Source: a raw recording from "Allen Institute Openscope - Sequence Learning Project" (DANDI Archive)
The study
Head-fixed mice on a running wheel passively watch three 2 s greyscale natural clips (A, B, C) while two-photon microscopy images four visual cortical areas at two depths each. It asks whether cortical neurons come to predict a learned sequence, and whether this is common to several areas.

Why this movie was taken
One of many recordings, not chosen for what it shows. Awake female mouse 688426 (145 days, Cux2-CreERT2;Camk2a-tTA;Ai93), area AM, 261 µm deep, 69 min into a training session, in the random-order part after 500 A-B-C repeats. GCaMP6f in upper-layer excitatory neurons brightens when a cell fires. Left: fluorescence; right: same field as dF/F against each pixel's clip median, 0 to +64%, so steady brightness is hidden. Speckle is noise. 142 frames over 59.32 s (about 0.42 s each, 4 raw frames averaged); 1.2 µm pixels; motion-corrected, smoothed. Onsets (s): grey -1.2, 8.8, 12.8, 16.8, 28.8, 42.8; A 0.8, 6.8, 18.8, 24.8, 48.8, 54.9; B 2.8, 4.8, 10.8, 14.8, 30.8, 36.8, 44.8, 46.8, 52.8, 56.9; C 20.8, 22.8, 26.8, 32.8, 34.8, 38.8, 40.8, 50.8, 58.9. Running averaged 20 cm/s or more in 3 s bins at about 0-3, 12-18, 33-39 and 48-54 s.

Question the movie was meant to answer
Which cells, if any, change activity, and is this related to clips, grey screen or running?

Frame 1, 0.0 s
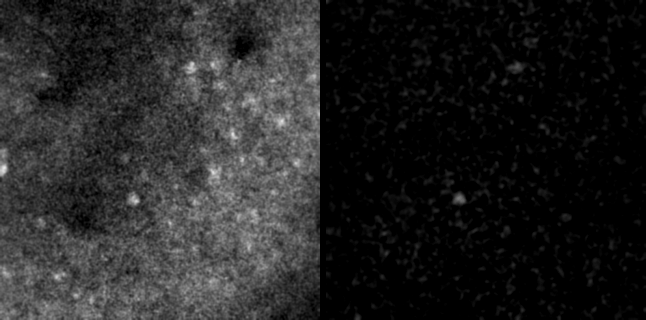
These are upper-layer excitatory neurons in area AM, a higher visual area on the medial side of mouse cortex. They receive feedforward input from V1, along with feedback and neuromodulatory input; in other studies, running improves AM's coding of visual speed (PMC12796763), yet AM cells correlate with running speed in both directions, on average negatively (PMC8967903). When a neuron spikes, calcium enters through voltage-gated channels and binds GCaMP6f, so the soma brightens quickly and fades over several hundred milliseconds. The random clip order, after 500 A-B-C repeats, separates responses to a clip itself from responses to its learned place in the sequence.

At this moment the mouse is 1.2 s into a grey screen and in a fast run, with clip A still 0.8 s away. The population is mostly quiet: one compact soma stands clearly above its own median, and a second, weaker spot rises among the bright cells farther up the field. Most other bright somata show little in dF/F, so their brightness reflects usual indicator level rather than current firing. The dark patches are probably blood vessels or their shadows. The active cell could be driven by running, by grey onset, by leftover calcium from the preceding clip, or spontaneously; one frame cannot separate these.

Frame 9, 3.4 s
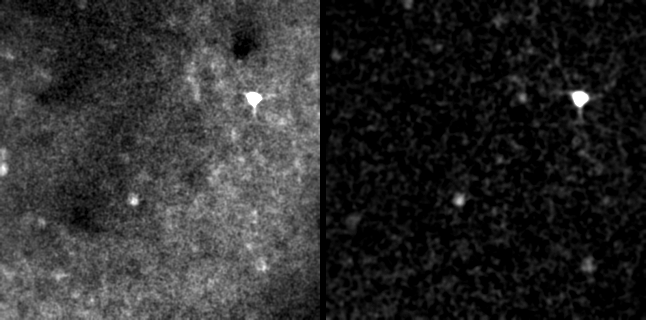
Different AM neurons fire in turn during clip A, and one then becomes far more active than the rest. The second cell noted earlier peaks at clip A's onset, too soon for A to have driven it, and is silent by 1.7 s, as another soma rises. By 2.1 s several more are active; that soma and a second one peak at 2.5 s, late in A, and are fading now. This turnover suits neurons picking out different moments of the clip, though one presentation cannot show that.

The brightest neuron begins rising by 2.1 s, before B starts at 2.8 s, and is now at its strongest, with calcium filling a growing area. B therefore did not start its response; late clip A content, running or spontaneous bursting could have. Anticipation of B is possible but untested. Calcium now reveals its proximal dendrites, probably through back-propagating spikes in a burst.

The compact soma active at the start faded during A but was back by 2.5 s, while A still played and the mouse still ran. B therefore did not recall it, and its on-off-on pattern within one run makes running alone a poor explanation.

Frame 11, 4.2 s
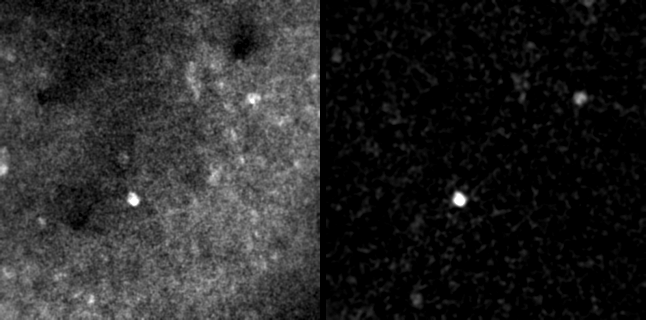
Activity has passed from one AM neuron to another within clip B. The cell with the large burst has largely stopped firing: its soma falls from saturated at 3.4 s to weak by 4.2 s, about as fast as GCaMP6f and calcium clearance allow once spikes cease. Its dendritic signal disappears first, probably because thin dendrites clear calcium quickly, though a weaker signal would also sink into the noise. The burst therefore crossed the A-B boundary but did not last through B.

Meanwhile the compact soma brightens at each step, so it is probably still spiking, 1.4 s into B. Its rise continues after the fast run ended near 3 s, which further weakens running as its drive; B content or spontaneous firing remain possible. A small cluster between the two rose weakly at 3.8 s and is already fading.

B repeats at 4.8 s: a B-driven compact cell should fire again at a similar delay.

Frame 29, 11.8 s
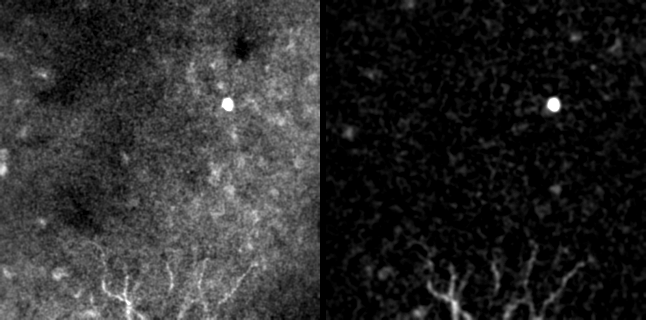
Firing keeps moving between sparse AM neurons, and the compact cell fails the repeat test. It peaks at 4.6 s, late in the first B, falls across the switch and is near baseline 0.7 s into the second B, when it was already active in the first. It rises weakly in late grey (10.5 s) but is not evident 1 s into the third B, so B content alone is a poor explanation. A neighbouring pair is bright through the second B and fades during A, but one member was already lit at 4.6 s, before that B began. A separate soma peaks at 6.3 s, late in the second B, and lingers weakly through A. The one clear cell in grey is already saturated at its onset (8.8 s), too early for grey to have driven it.

A soma near the lower edge rises at the end of grey and is saturated 0.1 s into B, so B did not start it. By 11.4 s, 0.6 s into B, a previously quiet soma saturates, and by 11.8 s branching dendrites fill with calcium at the field edge. Their soma probably lies outside the field or plane, with back-propagating bursts or dendritic spikes raising calcium. Both signals arose after B began, so B content fits, but neither appeared in the two earlier Bs. Running, binned from about 12 s, or rising arousal could also contribute.

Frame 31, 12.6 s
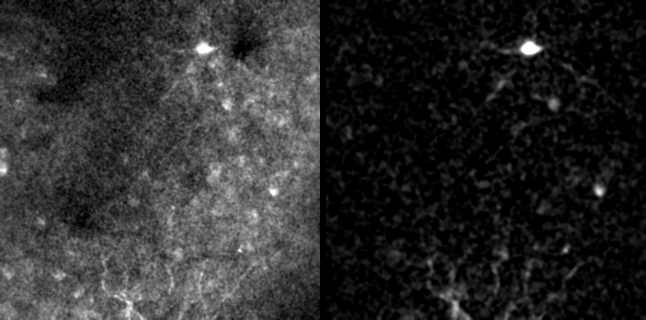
Firing passes to new AM neurons late in B while the earlier burst ends. The soma saturated at 11.8 s is still bright at 12.2 s and falls by about half by 12.6 s, so it has probably stopped or sharply slowed its spiking although B is still playing. The edge dendrites hold most of their signal at 12.2 s, then dim gradually, the thin branches more than the thick trunk, as expected if small processes clear calcium faster.

A neuron beside the vessel starts weakly at 12.2 s and saturates by 12.6 s. Calcium fills a process leaving its soma and probably the faint segments nearby, suggesting a burst strong enough to back-propagate. A smaller soma farther away rises over the same 0.4 s, perhaps through shared input.

Both rises precede the grey onset at 12.8 s, so grey did not start them. Late B content and the run binned from about 12 s remain tangled; activity lasting into grey would favour running or arousal, without excluding spontaneous firing.

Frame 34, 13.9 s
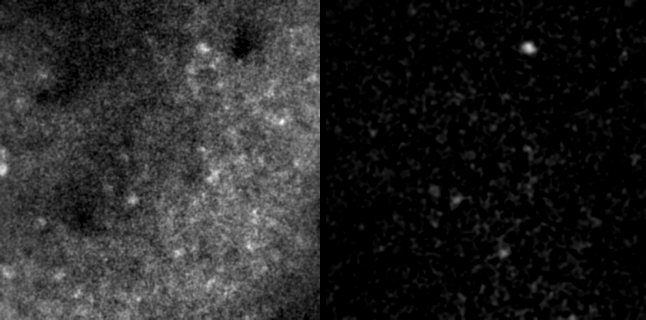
AM activity subsides within about a second of grey onset (12.8 s), though one neuron reaches its peak in grey first. The bursting cell beside the vessel has probably stopped or sharply slowed its spiking: its process fades by 13.0 s, while the soma is still saturated at 13.5 s and falls by nearly half by 13.9 s. Clipping hides when its decline began, so its glow in grey may be leftover calcium from late B, making my proposed grey-period test less decisive. The two smaller somata fade by 13.5 s; the edge dendrites keep over half their signal at 13.0 s and lose it by 13.5 s.

A soma above those dendrites, only faint at 12.6 s, brightens at 13.0 s, saturates by 13.5 s and collapses by 13.9 s. Residual calcium cannot explain that rise, so it probably fired a brief burst early in grey. Its faint start at 12.6 s precedes the end of the clip, so clip offset did not begin it, though offset could have strengthened it; running or spontaneous firing could also drive it. The grey onset at 16.8 s offers a repeat.

Running averages stay high from about 12 to 18 s, yet none of these cells sustains firing, so locomotion alone explains them poorly.

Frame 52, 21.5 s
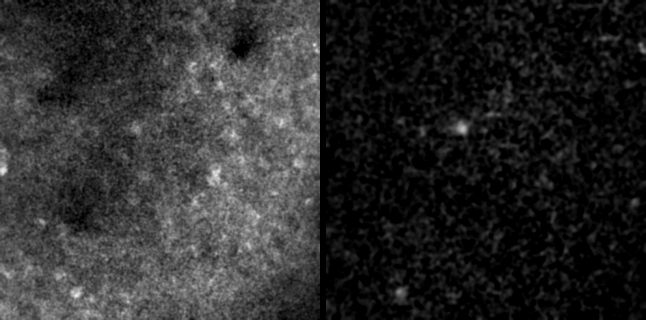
One AM neuron fires late in two Bs, though both fall within the same run. The cell beside the upper vessel, which burst late in the B that started at 10.8 s, is close to baseline 0.3 s into the next B, rises by 0.8 s, saturates at 1.2 to 1.6 s (16.4 s) and is weak again in grey (17.7 s). It started earlier in this B than in the last, by about 0.6 s. A close neighbour bursts with it but had stayed quiet in the previous B. The vessel cell is quiet at other moments of the run, so B content, perhaps amplified by locomotion, fits better than running alone; the Bs at 2.8 and 4.8 s, mostly without fast running, did not recruit it. B at 30.8 s, before the next fast run, can separate these.

Three other somata are bright just after B onset, but all were already lit 1.5 s into grey (14.3 s), so B started none of them. By 18.9 s, 0.1 s into A, an edge cell is bright after running ended, too early for A to have driven it; its second peak at 20.2 s implies renewed spiking.

The first C evokes little by 0.7 s: the central soma now active was already lit late in A (20.6 s). The soma that burst in the previous grey stays dark through the grey at 16.8 s, so grey onset does not drive it reliably.

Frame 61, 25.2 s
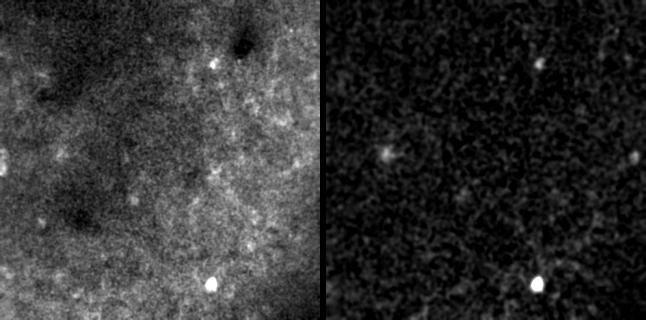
Sparse AM firing almost dies out as clip C repeats, then passes to new neurons around the switch to A. The central soma stays active about 1 s into the first C (21.9 s) and weakens by 22.7 s, but is not evident 0.8 to 1.2 s into the second. It began before the first C and also fired late in B at 6.3 s, so C content alone explains it poorly.

Two somata flanking the upper vessel fire abruptly by 24.4 s, late in the second C, and have faded by 25.2 s. Fast running is absent, so it is not needed for such bursts. Neither is the earlier late-B cell, which stays dark.

By 25.2 s, 0.4 s into A, the neuron that fired near the lower edge in grey at 14.7 s saturates and three others rise. A onset is plausible, but a faint rise at A onset suggests spiking began just before A could drive it. The surrounding neuropil also brightens, the whole field by about a tenth, so the weaker rises may be partly diffuse. C-to-A is also a trained transition, so prediction remains possible; the As at 48.8 and 54.9 s follow B and can help separate these.

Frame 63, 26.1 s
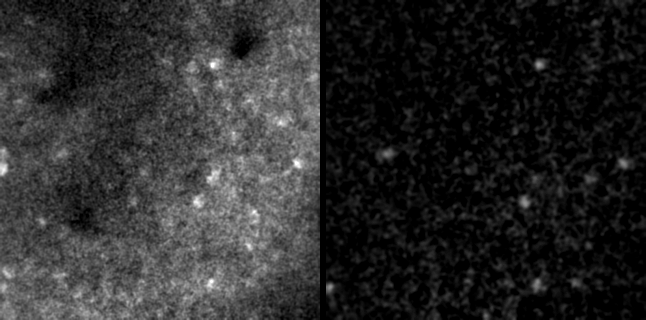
AM neurons active early in clip A are shutting down, and a weaker set takes over about 1.3 s in. The soma that saturated at 25.2 s is still clipped at 25.7 s, then collapses by 26.1 s, so it has probably stopped or sharply slowed its spiking. The cell on the opposite side of the field and the one beside the upper vessel both brighten further at 25.7 s and then dim. Their continued rise means they were probably spiking after A began, not just glowing with calcium left from C.

Meanwhile a soma between these cells goes from barely detectable at 25.7 s to clear by 26.1 s. Near the edge, one cell fades as its close neighbour lights up, so nearby neurons need not fire together.

Fast running is absent, so it is not needed for this turnover. Changing A content fits, but so would brief onset responses followed by spontaneous firing. The A at 54.9 s, which follows B just after a run, can test whether the same order returns.

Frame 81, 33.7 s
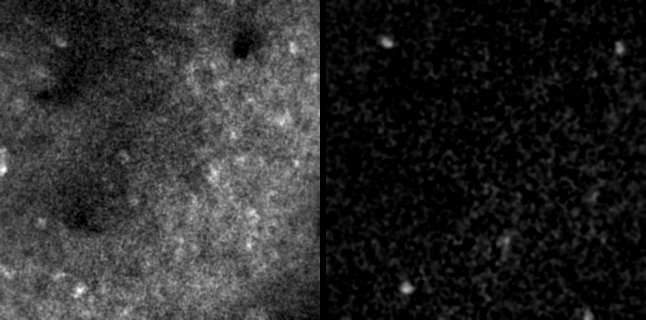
The late-B neuron fails its test without fast running, while firing keeps moving among other AM cells. The soma beside the upper vessel that burst late in two earlier Bs stays dark throughout the B at 30.8 s. A different soma, about 50 µm away, flares once at 32.4 s, 1.6 s into this B, and was not active in the earlier Bs. Both bursts of the first cell fell within one fast run, so its late-B firing may need locomotion, or the two may have coincided by chance.

Late in A (26.5 s), about eight scattered somata brighten together while the neuropil also rises, then mostly fade within 0.4 s; shared input fits, and slight axial motion could contribute. Late in the next C (28.6 s), two somata near the lower vessel rise, while those that flanked the upper vessel late in the second C stay quiet. A central soma, already active late in A, peaks in grey (29.9 s) and declines across B, and two others fire afresh in the same grey (29.4 s), so no clip is needed; spontaneous activity is possible.

By 33.7 s three other somata are active, one of them from 0.4 s into C. C onset and the run starting near 33 s are confounded here; C at 40.8 s, after that run, can help separate them.

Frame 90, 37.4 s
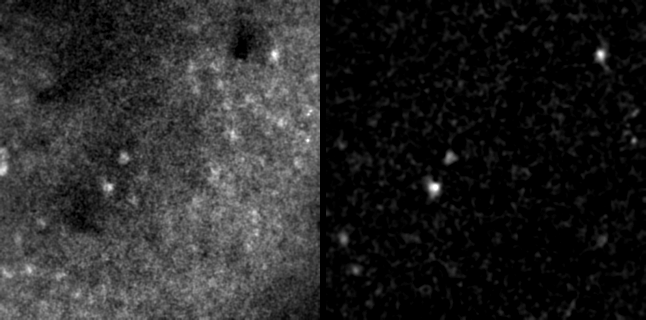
Firing keeps passing between sparse AM neurons although the fast run continues, and two adjacent somata beside the lower vessel take turns. The three somata seen at 33.7 s have faded by 34.5 s, as two others light up late in C. One of these is a neuron that flanked the upper vessel and fired late in the second C (24.4 s), at a similar delay but without fast running, and it has fired in no other clip so far. It stayed quiet late in the Cs at 20.8 and 26.8 s, and glows only weakly 0.5 s into the next C (35.3 s), so it is at best an unreliable late-C cell.

One of the adjacent pair jumps from silent to saturated between 34.5 and 34.9 s, then is nearly dark by 35.3 s, implying a brief burst. At 34.9 s the second C is only 0.1 s old, so spiking probably began before its onset could drive AM. Its neighbour, slightly offset, is bright at 36.2 s; both glow at 37.0 s, and the first dominates again by 37.4 s. Its two activations start around the end of each C, but the second grows into B, so late C content is only tentative.

By 37.4 s, 0.6 s into B, the other neuron that flanked the upper vessel at 24.4 s is bright. It lies across the vessel from the late-B cell and has now fired in both C and B. A soma above the pair, weakly active late in C at 28.6 s, also lights up.

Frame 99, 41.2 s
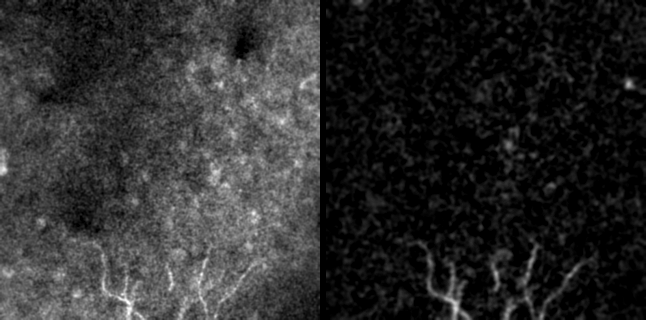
AM activity drops almost to silence late in B, one neuron builds up during C, and calcium then floods a dendritic tree seen before. The lower-vessel pair and the bright cell near the upper vessel fall by half or more by 37.9 s and are quiet by 38.7 s, so all have largely stopped spiking. The late-B cell does not brighten at any point in this B although the fast run continues, so the two earlier bursts need more than B and running together.

One soma climbs from 39.5 s to a peak at 40.4 s, 1.6 s into C, and is weak by 41.2 s. Its rise over about a second suggests accumulating spikes, from C content or spontaneous firing. The three-cell group of 33.7 s does not reappear together in this C, weakening C onset as its drive.

By 40.8 s, as the next C begins, branches at the lower edge are already half lit, and by 41.2 s they are full. C onset therefore did not start this. The branches match those of 11.8 s in detail, so this is probably the same tree; both halves brighten in step, as sibling branches of one neuron usually do in layer 5 cells of V1 (PMC6974354). They converge beyond the lower edge, so the soma probably lies outside the field or plane; a back-propagating burst or dendritic spike could fill them. A compact signal also lights up at a distant edge.

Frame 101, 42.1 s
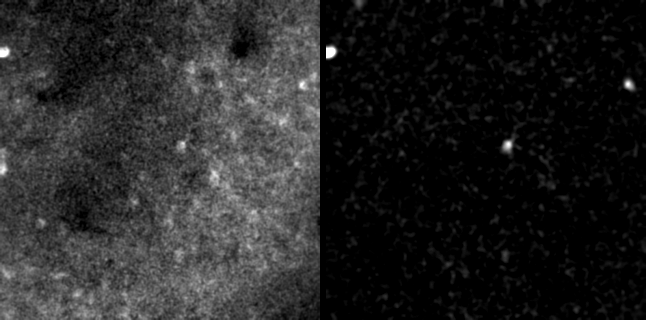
The dendritic calcium event ends within about a second, and AM firing moves to separate somata midway through C. All the branches lit at 41.2 s dim together by 41.7 s and are gone by 42.1 s. This suggests one brief burst or dendritic spike around C onset, with no sustained firing, and thin branches probably clear calcium quickly.

Two touching somata near the field centre flare around 41.7 s. One is the neuron that peaked late in the previous C (40.4 s) and had dimmed by 41.2 s, so its rebound implies renewed spiking, now 0.9 s into C; the other was silent before. By 42.1 s both are dark and a soma nearby, faint since 41.2 s, is clear. A cell at the opposite edge jumps from faint to saturated in the same 0.4 s, implying an abrupt burst 1.3 s into C. The distant edge signal persists and looks like a compact cell body, so that neuron is probably still spiking.

Fast running is absent and grey starts only at 42.8 s, so neither is needed. Changing C content fits, as does spontaneous firing; the C at 50.8 s offers a repeat, but during running.

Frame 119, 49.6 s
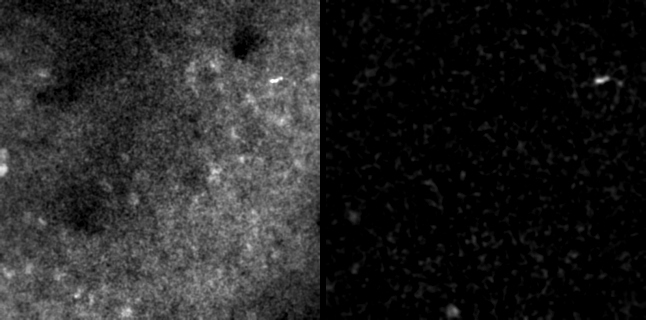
AM neurons fire without any clip, and the late-B cell stays silent again. The lower-edge dendritic tree fills twice more, 0.5 to 1 s into grey (43.3 to 43.8 s) and 0.7 s into the second B (47.5 s). The branches match those lit at 11.8 and 41.2 s, so the same tree is active in clips and grey, with no fast running near 43 s; no single stimulus or running state is required.

The central soma peaks at grey onset and fades through grey, while one farther down saturates by 44.6 s, before B starts at 44.8 s. B therefore did not start its burst. It is the neuron that burst in the grey at 13.5 s, although the greys at 16.8 and 28.8 s left it dark. It stays clipped past 46 s, is dimmer at 47.1 s and dark by 48.0 s; such a long signal suggests continued or renewed spiking, probably spontaneous or internally driven.

The soma near the upper vessel that is active in grey is the one seen at 24.4 and 37.4 s. The late-B cell on the other side of the vessel is dark through both Bs.

By 48.8 s, as A starts, a short process lights up without a visible soma and is brightest at 49.6 s, so A did not start it. Its parent probably lies outside the plane, or the calcium rise is local. The run beginning near 48 s could contribute.

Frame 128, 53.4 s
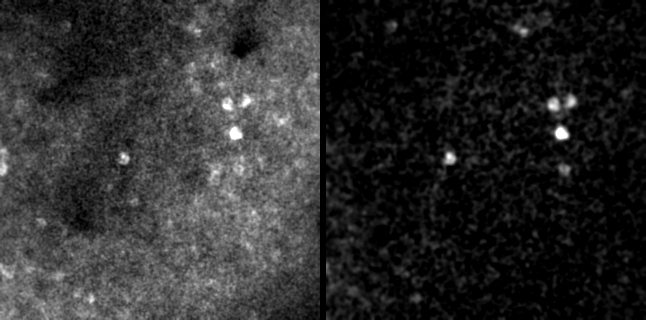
AM activity falls nearly silent early in C, then a group of neurons fires almost together early in B. Late in A (50.5 s), one soma saturates and another by the upper-left vessel is bright; both are fading by 50.9 s and gone by 51.3 s. The saturated neuron also peaked at 2.5 s, 1.7 s into the first A, the same delay as now. Both of those As fell during fast running, and it stayed dark in the three As without it, so late A content gated by locomotion is possible; two matches could be chance. The run continues, so locomotion alone does not sustain its firing. Neither the edge-cell burst of 42.1 s nor the dendritic event recurs in this C.

At 53.4 s, 0.6 s into B, four mostly clustered somata rise from near baseline, one saturating, beside a cell already weakly active in C. Three of them had fired at about this delay before, each in a different B: the soma saturated at 11.4 s, a weak one at 31.6 s and the isolated cell at 37.4 s. Early B content that recruits each cell only sometimes therefore fits, but no such group appeared together in the Bs before. C-to-B is untrained, so surprise is possible, yet untrained A-to-C brought silence at 0.5 s. Slight axial motion could exaggerate the synchrony. B at 56.9 s offers a repeat.

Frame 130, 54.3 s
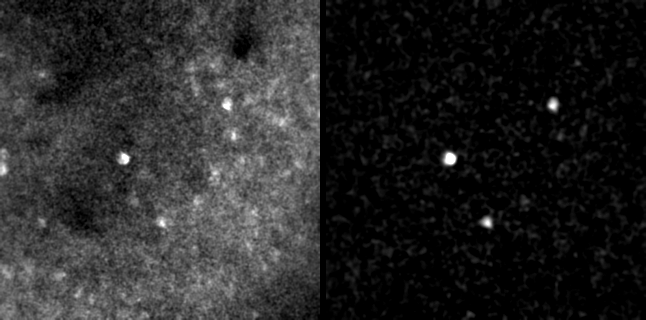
The AM neurons that rose together early in B now part ways, so shared input may have started them but did not hold them in step. The soma saturated at 53.4 s is weak by 53.9 s, implying a brief burst, and the faintest member is already dark. Over the same 0.4 s, one clustered neighbour and the isolated soma brighten to saturation, so both were still spiking about 1 s into B. By 54.3 s the neighbour is dimming, its close partner is dark and the isolated cell is still clipped. Such opposite changes argue against axial motion, which I raised earlier, as the main cause.

Another soma, faint at 53.9 s, is clear 1.5 s into B. Changing B content fits this turnover, but the run ends near 54 s, so falling arousal or spontaneous firing remain possible. The dimming neighbour is the cell that was saturated 0.6 to 1.4 s into the B at 10.8 s, so its timing in B has now repeated once, against silence in most other Bs. B at 56.9 s, outside the binned run, can test this order.

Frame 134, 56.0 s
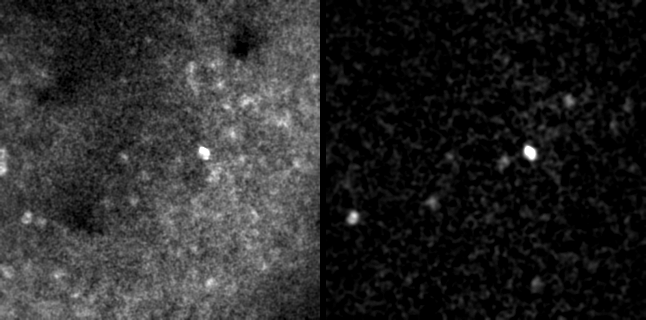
AM firing passes from the late-B neurons to new ones during clip A, after the binned fast run. The upper and lower somata fade progressively from 54.7 s, consistent with reduced or stopped spiking. The isolated cell drops by 54.7 s, brightens again by 55.1 s and is almost dark by 56.0 s. Decay alone cannot produce that rebound, so it probably fired a second burst around the switch to A. At only 0.2 s into A, late B content or ongoing activity could have started it.

Beside the lower vessel, a neuron goes from faint to saturated by 55.5 s, then dims by 56.0 s, implying a brief burst. A central soma instead builds from faint to saturated over about 0.8 s, suggesting accumulating spikes. Changing A content fits this staggered pair, as does spontaneous firing.

Of the neurons active early in the A at 24.8 s, one returns: the cell that saturated then near the lower edge is weakly lit at 55.5 s, 0.6 s into this A, while the others stay dark. It also fired in grey at 14.7 s and skipped the other As, so its link to A is weak. B-to-A is untrained, so surprise also remains possible.

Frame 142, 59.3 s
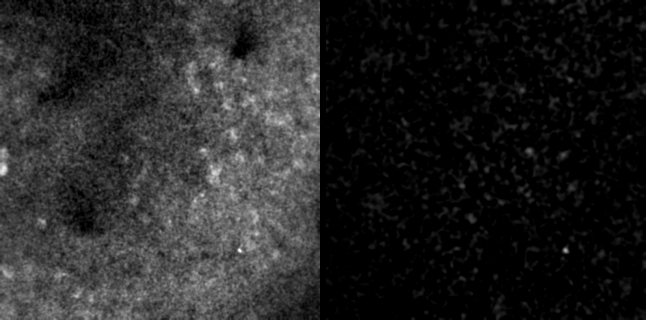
AM firing passes between a few neurons across the A-to-B switch, then falls almost silent early in C. The central soma stays saturated from A into B (57.2 s), too long for one brief burst, and then fades over about 2 s, so its spiking probably tapered off and did not start with B. A soma nearer the upper vessel, faintly active in A and clearly brighter before B starts, saturates by 57.2 s beside a dimmer neighbour. Both belong to the early-B cluster of 53.4 s, so two of those five cells recur, now without fast running. Their rise began just before this B, however, and the other three stay dark, so early B content is only partly supported. A-to-B is a trained transition, so anticipation is possible but untested.

Another upper soma brightens late in A (56.4 s), dims, saturates 1.2 s into B and is weak at C onset. That rebound requires renewed spiking. It is not the late-B cell, which lies about 50 µm away and stays dark.

At 59.3 s no soma stands out clearly. Overall, sparse neurons fire in clips and grey, none tracks running steadily, and the few repeats leave clip tuning and prediction unproven.

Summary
Upper-layer excitatory neurons in AM combine input from V1 with feedback and neuromodulatory signals. Spiking admits calcium, and GCaMP6f reports it with a fading tail; single spikes are often missed in this mouse line under population imaging (PMC8060029), so a dark soma may still fire a little. Here activity was sparse and kept changing hands: on average two or three cells were active at once, through clips and grey. One neuron burst strongly across the first A-B switch (2.1-4.2 s), and another beside the upper vessel burst late in B at 12.6 and 16.4 s, with calcium reaching its process. It stayed dark in every later B. What is probably one dendritic tree at the lower edge filled four times (11.8-13.0, 40.8-41.7, 43.3-43.8 and 47.5-48.0 s). Firing nearly died out at 23.6, 38.7 and 51.3 s, most often in C. Several neurons rose together early in B (53.4 s) and diverged within a second. Neurons also fired afresh in grey (14.3, 29.4 and 44.6 s), so clips were not required.

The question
The movie answers partly. Individual AM neurons clearly change activity, but clip tuning of any one cell is unproven. The upper-vessel cell fired in only two of ten Bs, both in one fast run. One neuron fired 1.7 s into both As that fell during fast runs and in none of the other four, so late A gated by running is possible. Three cells of the 53.4 s group had each fired at about that delay in one earlier B, and two members recurred around 57.2 s. In V1, natural clips likewise evoke brief, precisely timed episodes whose size varies between repeats (PMC8397750). Across the population, activity at matching delays was slightly more alike between repeats of the same stimulus than between different ones (correlation higher by 0.02-0.03), more than expected from shuffled labels. The effect is small and strongest for C and grey; many Cs came close together, so slow drift may contribute. The number of active cells was the same during and outside fast running (2.5), and no followed cell tracked running steadily, though running could still change gain. No cell responded consistently to grey onset. Prediction cannot be judged: each trained transition occurred at most three times, and running varied with it.

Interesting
1. A dendritic tree lit as a whole, without a clear soma, in B, at C onset and in grey. Back-propagating bursts or dendritic spikes could do this. Coordinated filling and the match between events are fairly certain; the cause is not, and one or two neurons could be involved. Fast multiplane imaging of soma and branches would show which leads.

2. Small structures brightened alone: a short process at 48.8-50.5 s, and a soma-smaller spot at the same place at 12.6, 20.6, 57.2 and 59.3 s. They could be local dendritic calcium, boutons, or parts of neurons crossing the plane. The repeats make real signals likely, but their identity is unsure. A z-stack, raw-frame inspection and sparse labelling could identify them.

3. Close neighbours took turns (25.7-26.1 and 34.9-37.4 s), and cells that rose together diverged (53.4-54.3 s). This could mean different inputs, local inhibition or chance. The timing is clear at this sampling, but the mechanism is a guess. Pairwise correlations over many repeats against shuffled data, with axial motion checked, would test for structure; silencing interneurons would test inhibition.

